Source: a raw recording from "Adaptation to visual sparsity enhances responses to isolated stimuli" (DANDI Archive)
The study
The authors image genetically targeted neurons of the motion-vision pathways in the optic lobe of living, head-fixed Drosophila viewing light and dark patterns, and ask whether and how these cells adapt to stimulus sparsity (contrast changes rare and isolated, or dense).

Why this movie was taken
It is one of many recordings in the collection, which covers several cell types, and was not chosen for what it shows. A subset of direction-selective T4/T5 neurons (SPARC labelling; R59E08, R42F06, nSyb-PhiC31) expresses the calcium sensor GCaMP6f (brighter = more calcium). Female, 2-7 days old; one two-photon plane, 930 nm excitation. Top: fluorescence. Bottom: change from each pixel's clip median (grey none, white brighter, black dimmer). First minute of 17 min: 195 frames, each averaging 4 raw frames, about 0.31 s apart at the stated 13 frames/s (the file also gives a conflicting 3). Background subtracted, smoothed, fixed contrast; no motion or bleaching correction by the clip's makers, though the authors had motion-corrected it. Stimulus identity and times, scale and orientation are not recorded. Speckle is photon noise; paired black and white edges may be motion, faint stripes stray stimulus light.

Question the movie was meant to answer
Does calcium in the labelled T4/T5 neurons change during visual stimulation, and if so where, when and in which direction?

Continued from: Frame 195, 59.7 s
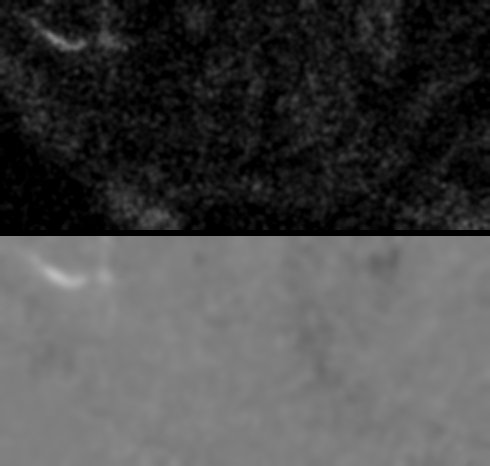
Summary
T4 and T5 cells compare inputs from neighbouring points in visual space, and in other work each responds best to one direction of motion. GCaMP6f shows the calcium that enters when they depolarize. Here most labelled neurites stayed near baseline while calcium rose in a few places at a time, gathered into episodes. After about 9 quiet seconds, a compact spot, a thin process and its paired blob flared by 11.4 s, then a central spot, a beaded arbor with the long fibre and edge cluster, and a border cluster in turn between 12.0 and 14 s. At 23.7-26 s the fibre's arbor, a tuft with a bent process, and neurites at a fork lit in succession. At 32.9-35 s a curved band, the fibre's arbor, and then the spot, edge loop and bent process followed. A weaker series ran from 45.5 to 53.5 s: both border clusters, the fork, then the thin process of 11 s, which lit again at the end.

Two clusters on the upper border behave differently: the first at 13.5-16, 20-25 and 46 s, the second at 9-12, 26-29, 34-41, 46-49 and 53-55 s.

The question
The movie answers most of this. Calcium clearly changes, locally and almost always upward. At the episode peaks about 15% of the field was well above its median, and between episodes almost none; clear decreases never reached 1% of it. The strongest single case is at 34.5 s, when spot and edge loop rise within one frame and halve every 0.35 s from 34.8 s while the other edge site stays flat. Another fly with the same labelling, also filmed from the start of its recording, was nearly silent until 9 s and then active near 12-14, 24, 34-36 and 46-48 s, close to this fly. Shared timing in two animals favours a common stimulus sequence over spontaneous activity, though an alternating rhythm alone could give some of the match, and stimulus times are missing. So direction selectivity and dependence on sparsity cannot be tested here. GCaMP6f reports inhibition poorly, so absent decreases do not rule it out. Small plane shifts make thin processes less reliable.

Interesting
1. Separate neurites run to different sites: the long fibre to the edge cluster, the bent process to the edge loop, a third to the paired blob. They may be different cells in retinotopic order. In electron microscopy T4 and T5 cell bodies lie in the lobula plate cortex and their fibres turn back at the dendrite (PMC6797552), so edge patches could be cell bodies or endings. Volume imaging and single-cell tracing would decide.

2. Calcium halved in about 0.35 s in the 34.5 s group but took 1.3-1.9 s at the fork and its strands. The first border cluster did both: 1.5 s after 14 s, 0.4 s after 46 s. That makes sustained input likelier than slow clearance at this site; for the fork it remains open. Simultaneous voltage and calcium imaging would separate these.

3. Episodes began roughly every 11-12 s, and neighbouring parts often lit in sequence within 1-2 s. Motion crossing the retinotopic map could do this. Aligning all 17 minutes with the stimulus log, and comparing with darkness, would test it.

